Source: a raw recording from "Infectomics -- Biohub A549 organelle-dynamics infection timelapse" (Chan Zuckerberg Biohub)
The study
Live A549 human lung adenocarcinoma cells carrying fluorescent reporters are imaged over time on Mantis, a combined label-free and light-sheet microscope, to follow organelles and cells with and without virus. The conditions listed with this marker are dengue virus at MOI 5 (well B4) and an uninfected control (well C3), nine fields each.

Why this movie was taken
It is one field of well B4 (dengue, MOI 5) in a systematic collection, not chosen for what it shows. Top: fluorescence, green = H2B (nucleus), magenta = CAAX (plasma membrane). Bottom: label-free phase of the same field, one plane. No channel here reports which cells are infected. 44 frames, 27.9 min apart, from 4.5 to 24.5 h after infection (taking the archive's 'hours post perturbation' as the first frame); 0.201 µm per pixel. Fluorescence is a projection that may not span the cells' whole depth, shown at fixed contrast with gamma 0.7; the brightest parts can saturate. Bleaching, drift and focus are not corrected. Other fields of this well may overlap this one, so they are not independent replicates.

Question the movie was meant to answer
What, if anything, changes in the nuclei, plasma membrane and overall form of cells exposed to dengue virus over this period, and how does this compare with uninfected cells?

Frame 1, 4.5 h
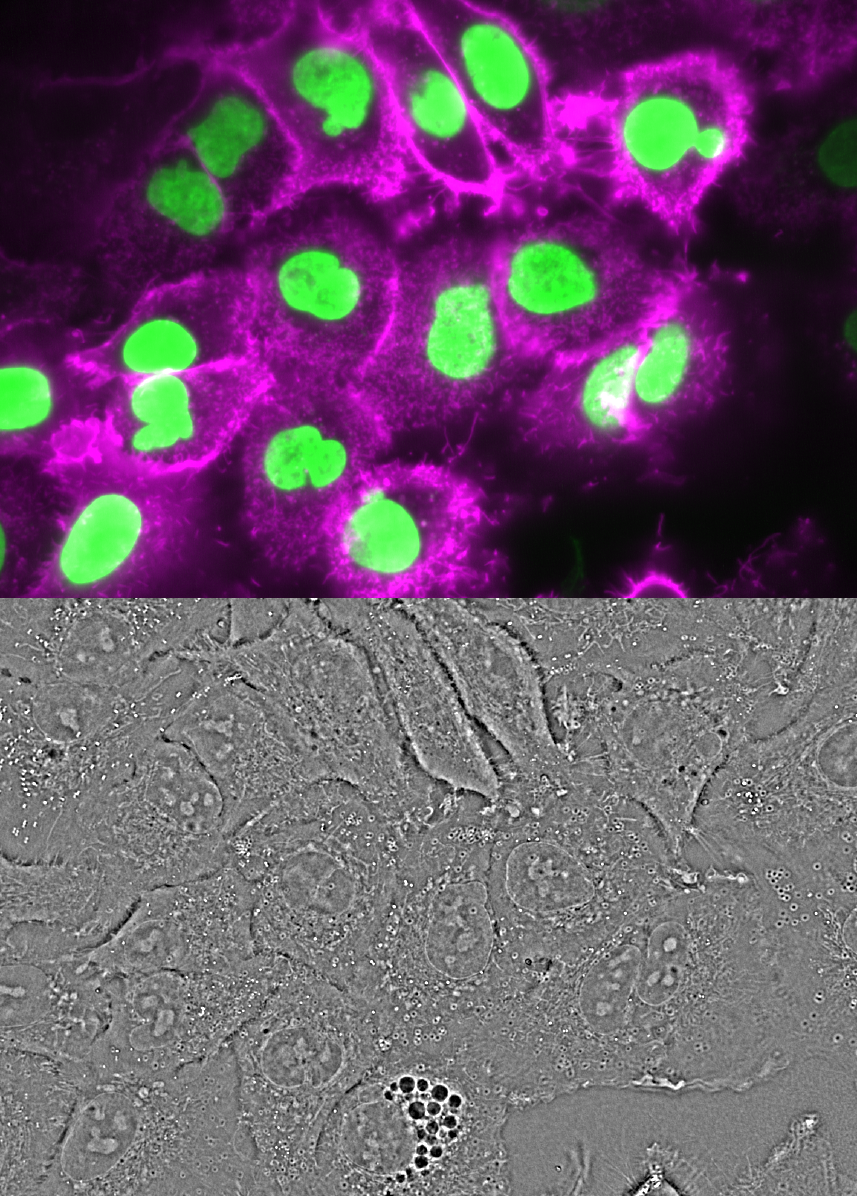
These are A549 lung epithelial cells, a flat, adherent carcinoma line whose cells spread against one another and still crawl and divide. H2B is built into nucleosomes, so it reports nuclear shape and chromatin packing. The CAAX tag is a lipid anchor that holds its reporter mainly on the plasma membrane, with some on internal membranes. Dengue enters by endocytosis and replicates its RNA in the cytoplasm on remodelled ER, so neither marker reports infection itself. The experiment asks whether that hidden work eventually alters nuclei, surface or cell form.

At 4.5 h the layer looks alive and well attached. Cells are spread, with a cell-free gap at one edge, and CAAX marks cell borders, fine surface projections and thin fibres. Nucleoli are distinct in phase in most cells and no labelled cell has rounded up for mitosis; H2B is saturated in many nuclei, so a cell in late G2 or early prophase could not be told from its chromatin texture. Several nuclei are already notched or lobed, and one carries a small bud of chromatin. Known dengue kinetics make a viral cause unlikely this early; such irregularity is common in aneuploid cancer lines, so this is probably the baseline. One cell holds a cluster of large, round, high-contrast bodies beside its nucleus, possibly lipid droplets or vacuoles. Reporter level varies widely, and some cells seen in phase are nearly unlabelled.

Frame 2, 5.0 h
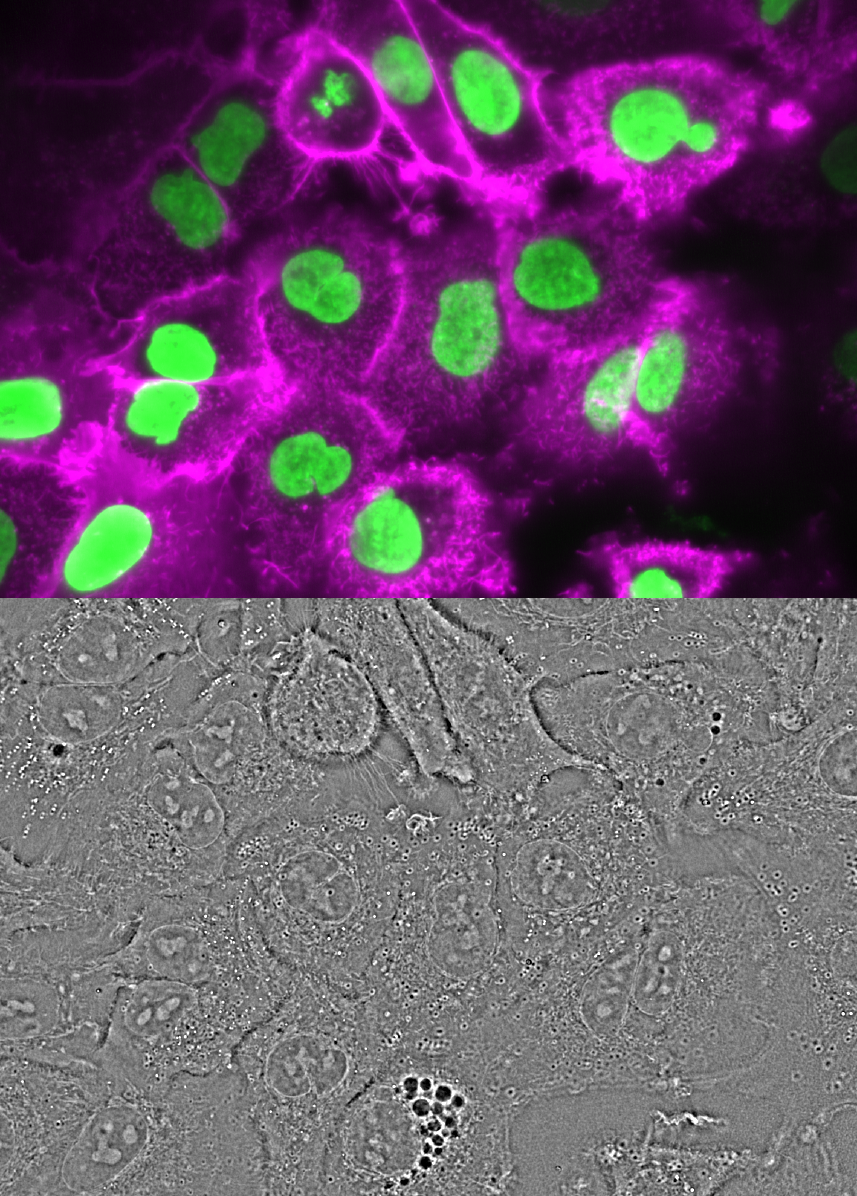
One cell at the upper edge of the group has entered mitosis since 4.5 h. It has pulled in its spread margin and rounded up, and its notched nucleus is now a small, irregular clump of H2B-labelled chromosomes, with no nuclear outline or nucleoli visible in phase. This looks like prometaphase or early metaphase. CAAX outlines a smooth rounded cortex, and thin retraction fibres still tether the cell to where it had spread, which argues against death by shrinkage and blebbing. The cell was probably already in late G2 or prophase at 4.5 h.

The neighbours stay spread with distinct nucleoli. The budded nucleus keeps its bud, and the notched nuclei keep their lobes, as expected of baseline shape. A cell bordering the gap has advanced into it, bringing its nucleus into view. This is ordinary division and crawling; nothing here points to dengue.

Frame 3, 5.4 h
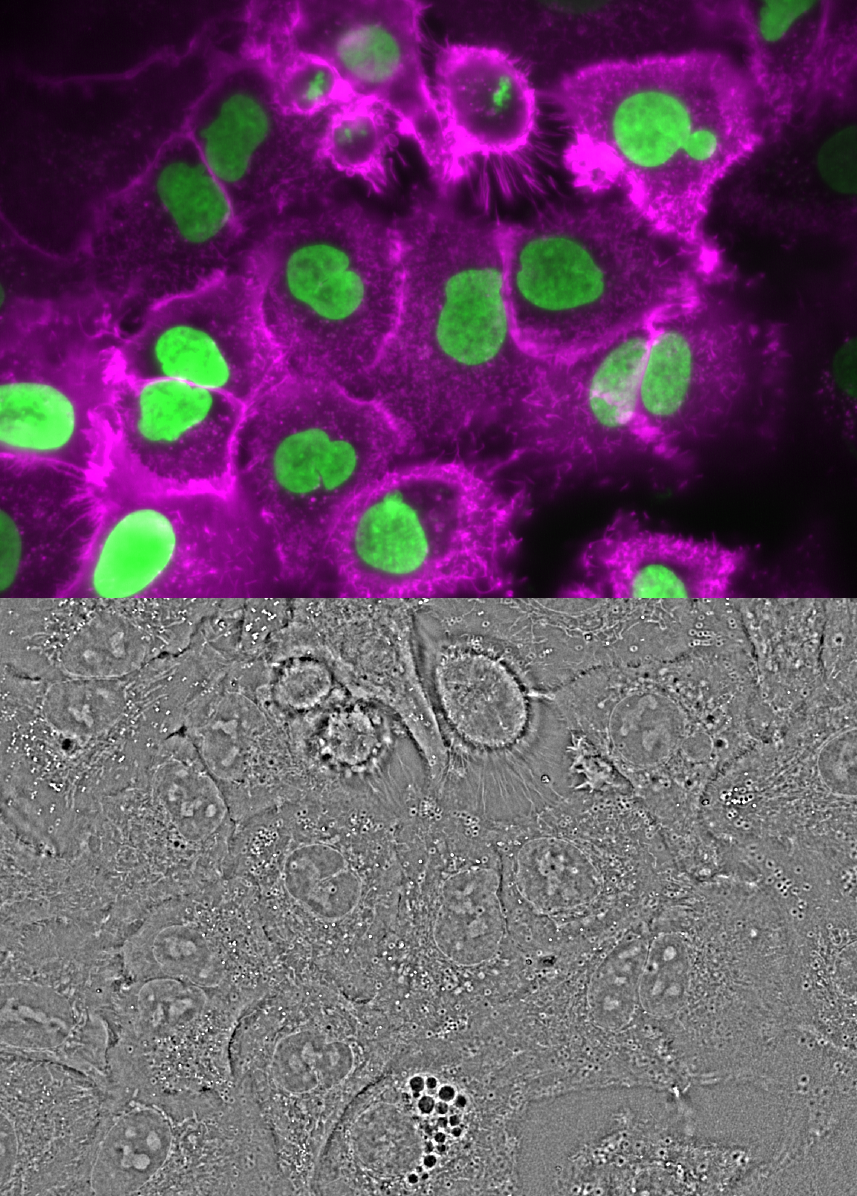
The mitotic cell from 5.0 h has divided. Two small, rounded daughters now lie side by side where it stood, each with a compact H2B mass, so anaphase and at least furrow ingression fit within 28 minutes. That fast, symmetric outcome supports ordinary mitosis over death. One daughter has a knobbly, blebbed surface, common in late cytokinesis when cortical tension is uneven; whether the two are fully separated cannot be told here. Their chromatin looks faint, possibly because rounded cells rise beyond the projected depth.

A neighbour that was flat with a smooth, intact nucleus has now rounded up too. Its chromosomes form a narrow bar, consistent with a metaphase plate seen edge-on, and a fan of CAAX-labelled retraction fibres marks its former footprint. It was probably already in G2 at 5.0 h.

The other nuclei keep their notches and bud, with nucleoli intact. The cells are still cycling, with no visible effect attributable to dengue.

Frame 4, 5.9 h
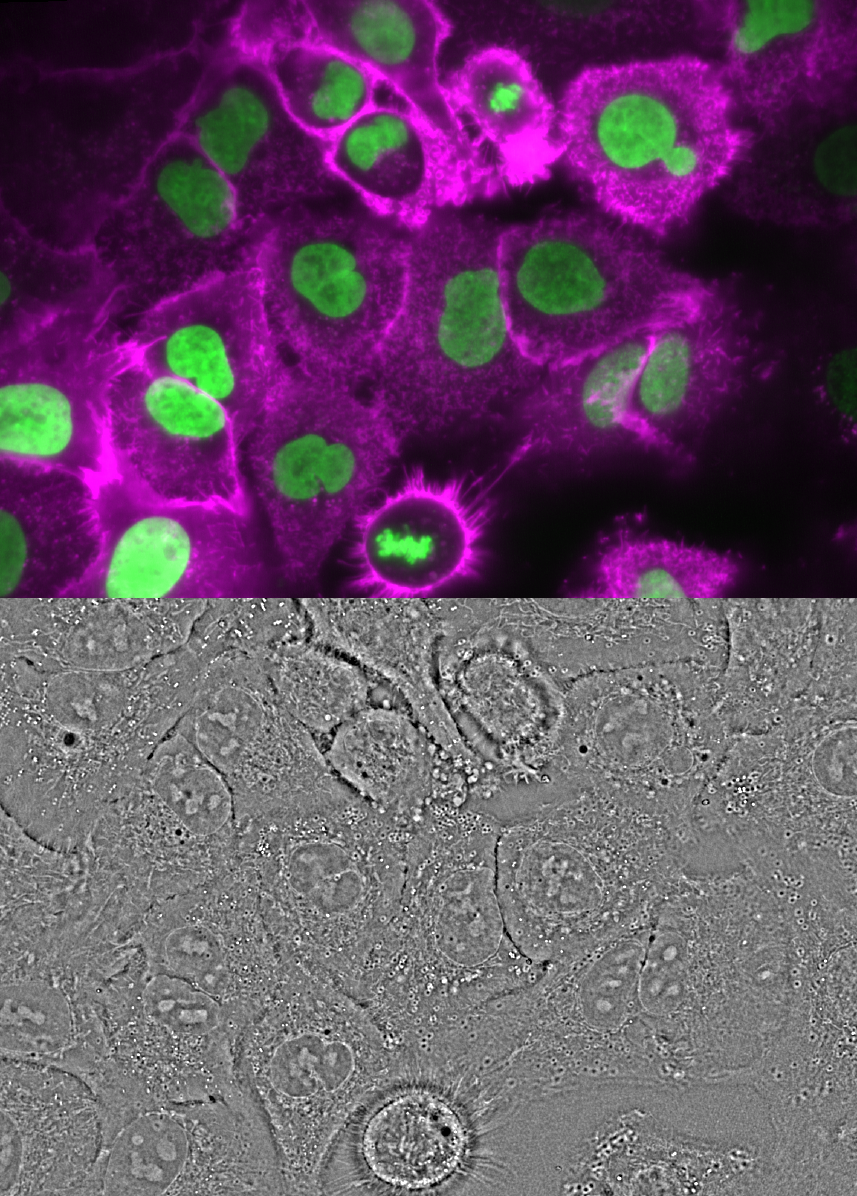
The layer keeps cycling: one division is finishing while a third cell enters mitosis. The cell with the large round bodies, whose nucleus was intact at 5.4 h, has rounded up on spiky retraction fibres. Its chromosomes form a ragged bar, so nuclear breakdown and near-complete alignment took under 28 minutes. Only a couple of dark bodies remain visible; the rest were probably carried out of the imaged plane as the cell thickened.

The daughters born by 5.4 h are flattening, and their chromatin has expanded into bent, early-G1-like nuclei. Their clearer H2B supports the earlier guess that rounding had lifted the chromatin out of the projection.

The second mitotic cell still has a compact chromosome mass, but has lost most of its fibre fan and has CAAX-rich membrane piled at one side. I cannot tell delayed metaphase from anaphase viewed along the spindle.

The budded nucleus is unchanged, though its cell has pulled in its margin. Nothing here specifically suggests dengue.

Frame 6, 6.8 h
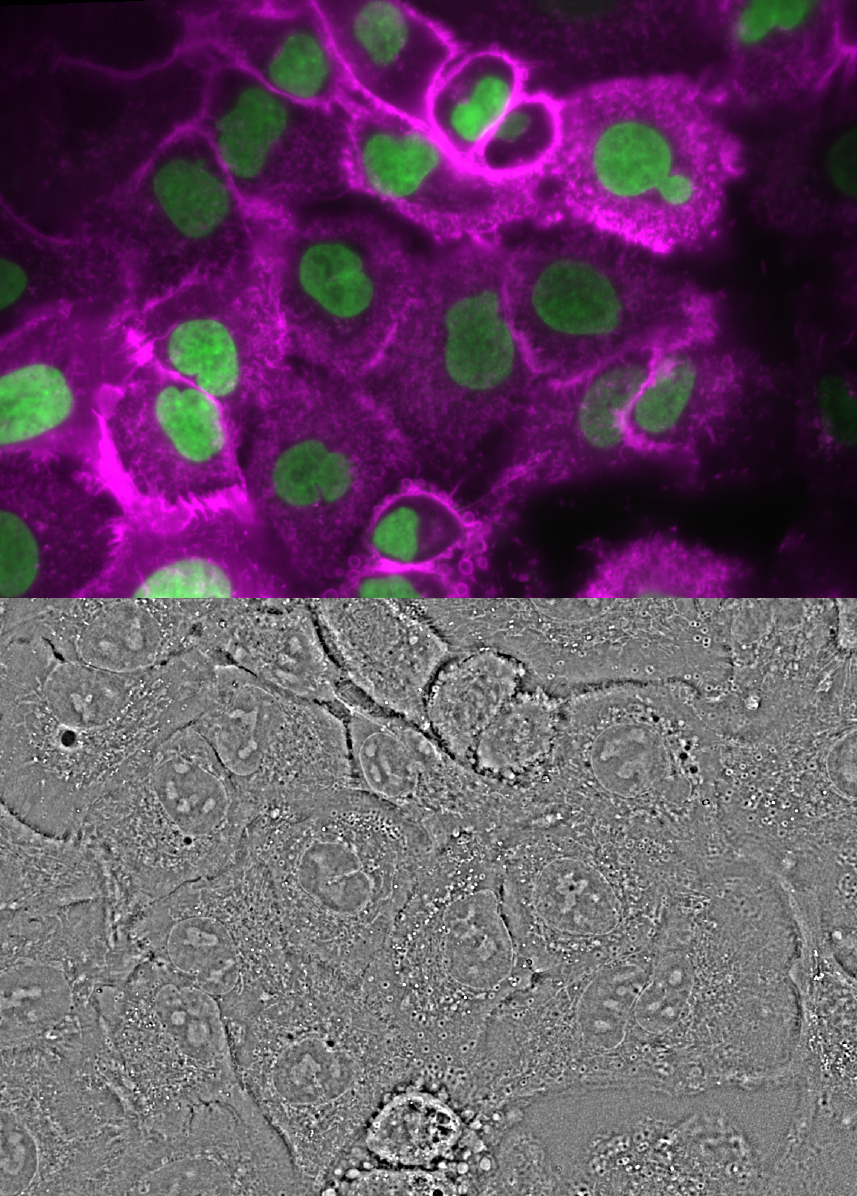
Both remaining mitotic cells have now divided, so three divisions have finished since 5.0 h. The upper cell, ambiguous at 5.9 h, had split by 6.4 h into two rounded daughters pressed together. Their H2B has since filled out into nuclei, one dimmer, probably because it sits partly outside the projection.

The cell with large bodies held condensed chromosomes through 6.4 h, then separated them and rebuilt smooth nuclei within 28 minutes. The reoriented chromosome array at 6.4 h suggests that the spindle turned or tilted before anaphase. CAAX-lined blebs surround the daughters, which fits cortical relaxation late in cytokinesis better than death, as the visible nucleus is whole. Dark bodies reappear in that daughter, supporting their displacement out of focus rather than loss.

The first daughters have spread further, and nucleoli are visible in phase, showing they have re-entered interphase. Neighbours keep their notches, bud and nucleoli. Dengue, if replicating here, has not prevented these divisions.

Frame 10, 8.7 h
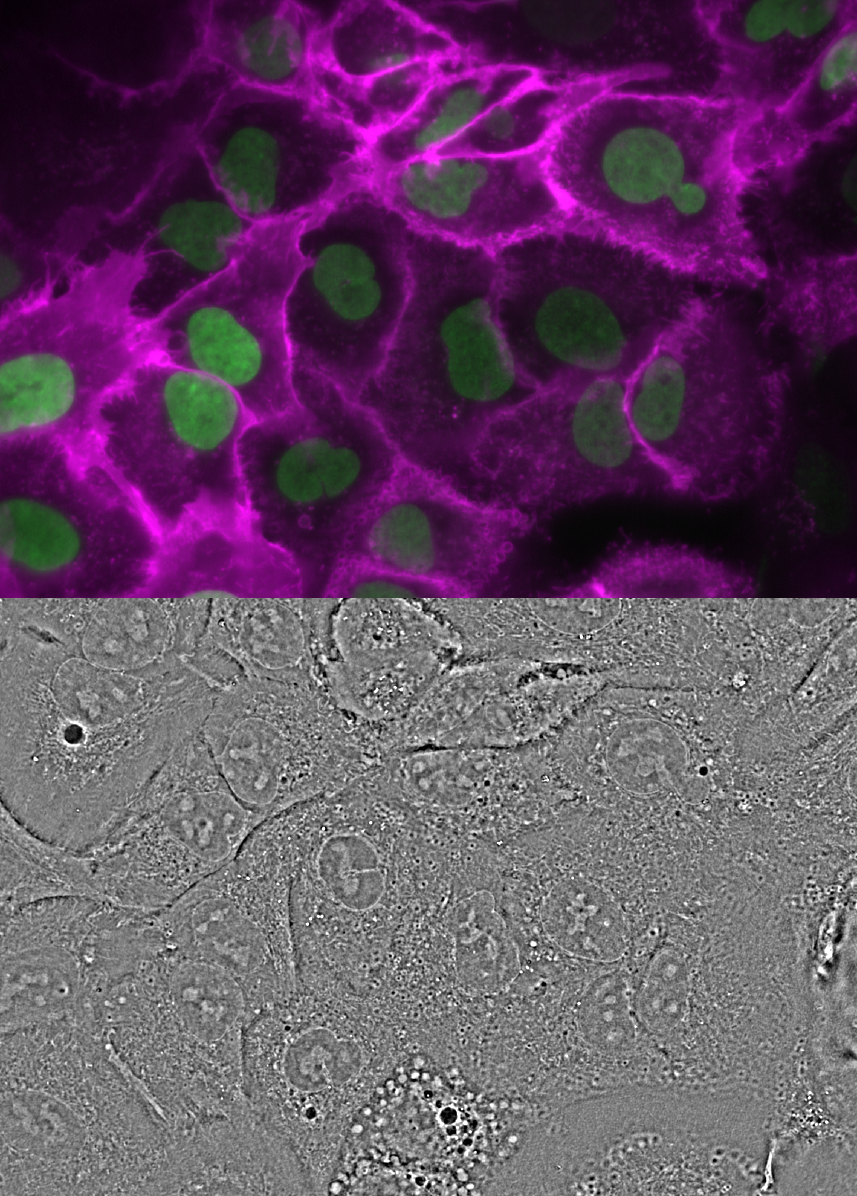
A fourth cell divided in this interval, so the layer is still cycling at 8.7 h. At the upper edge, a spread cell with an intact nucleus at 6.8 h was a smooth sphere with compact chromosomes by 7.3 h, and two rounded daughters replaced it by 7.8 h. The earlier pair beside it has flattened into long cells wedged together, probably restoring adhesion in a crowded space.

The visible daughter with large bodies has also respread around a whole nucleus, yet clusters of round bodies in phase and small CAAX rings at its edge persist. Cytokinetic blebs usually retract within minutes, so my cortical-relaxation explanation now looks incomplete; some may be vacuoles or lasting surface vesicles.

At the gap, cells have extended thin lamellae, and CAAX-rich seams between neighbours look more continuous, though a focus change may sharpen them. H2B dims steadily from frame to frame, as bleaching would produce. The budded nucleus is unchanged. No viral effect is evident.

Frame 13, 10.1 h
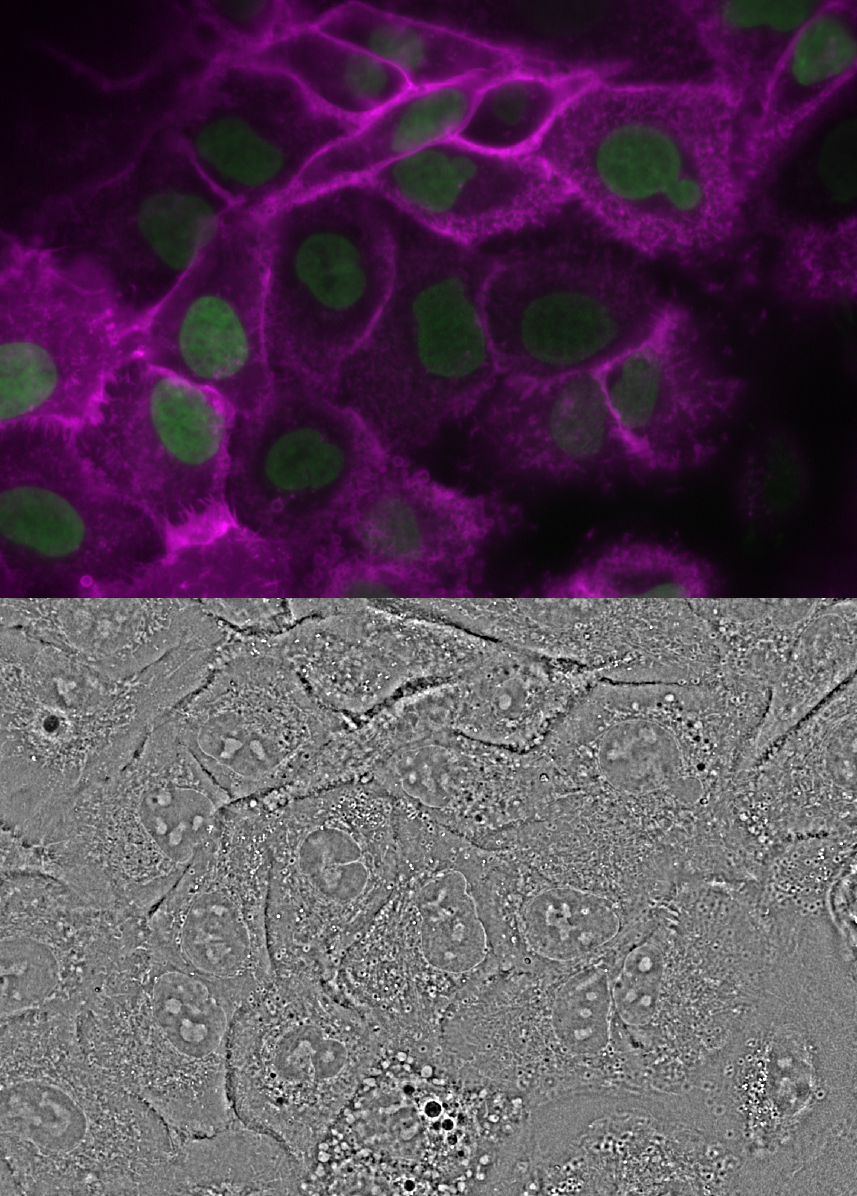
No cell visibly enters mitosis between 8.7 and 10.1 h; the labelled nuclei remain whole, so the early run of divisions has paused. Four divisions in one small field could simply have clustered by chance, so this lull is not evidence of viral arrest. The last pair of daughters, at the upper edge, has flattened and spread, each around an interphase nucleus.

Contacts keep remodelling. Beside the lower-left cells, a broad CAAX-rich overlap thins to a strand by 9.6 h, leaving a small spiky patch, probably as one lamella retracts from its neighbour.

The daughter with large bodies keeps CAAX rings at its edge, matching a region of round bodies in phase. More than three hours after division, this favours membrane-bounded vacuoles or stable surface vesicles over cytokinetic blebs. The bodies predate division, so dengue is not needed to explain them.

H2B signal has fallen to about a quarter since 6.4 h. Uninfected cells imaged on the same schedule lose theirs at nearly the same rate, so this is mainly bleaching and not a response to virus. The bud and notches persist.

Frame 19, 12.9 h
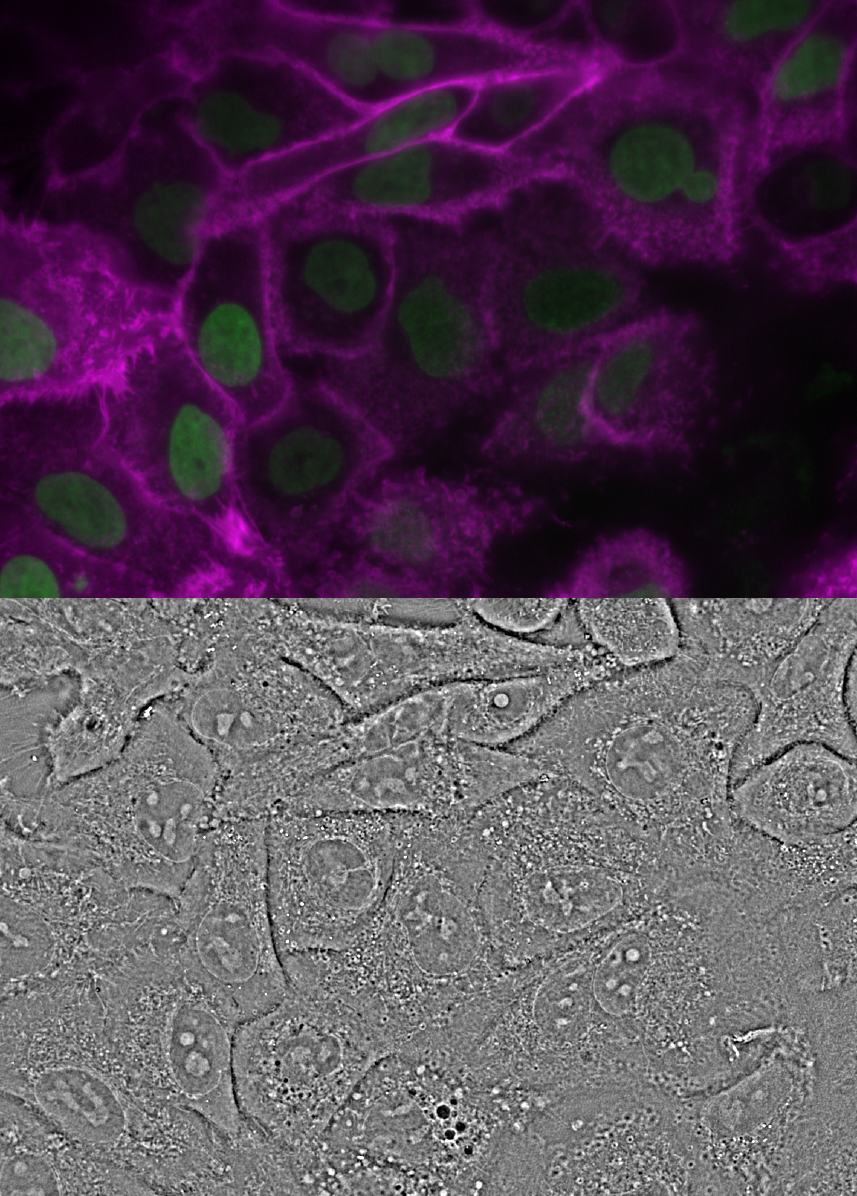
The labelled cells stay in interphase through 12.9 h, and the layer's main activity is crawling and contact remodelling. Weakly labelled cells may still be cycling: at the right edge, one that was rounded with fine retraction fibres at 11.0 h spreads around an interphase nucleus by 11.9 h, and two rounded cells abut at the upper edge at 12.9 h. Both fit recent division, but no chromosomes were resolved, so my earlier "lull" applies only to labelled nuclei.

In the lower-left group, one nucleus becomes clearly dented by 11.9 h, then elongates and largely smooths by 12.9 h. Such reversibility favours mechanical squeezing by neighbours or its own cytoskeleton over lasting nuclear damage. The CAAX-rich contact below it narrows to a tethered tuft.

The daughter with large bodies keeps its dark cluster but shows far fewer pale ones, through loss, flattening or a focus change. The chromatin bud persists, and nucleoli remain distinct. No change points specifically to dengue.

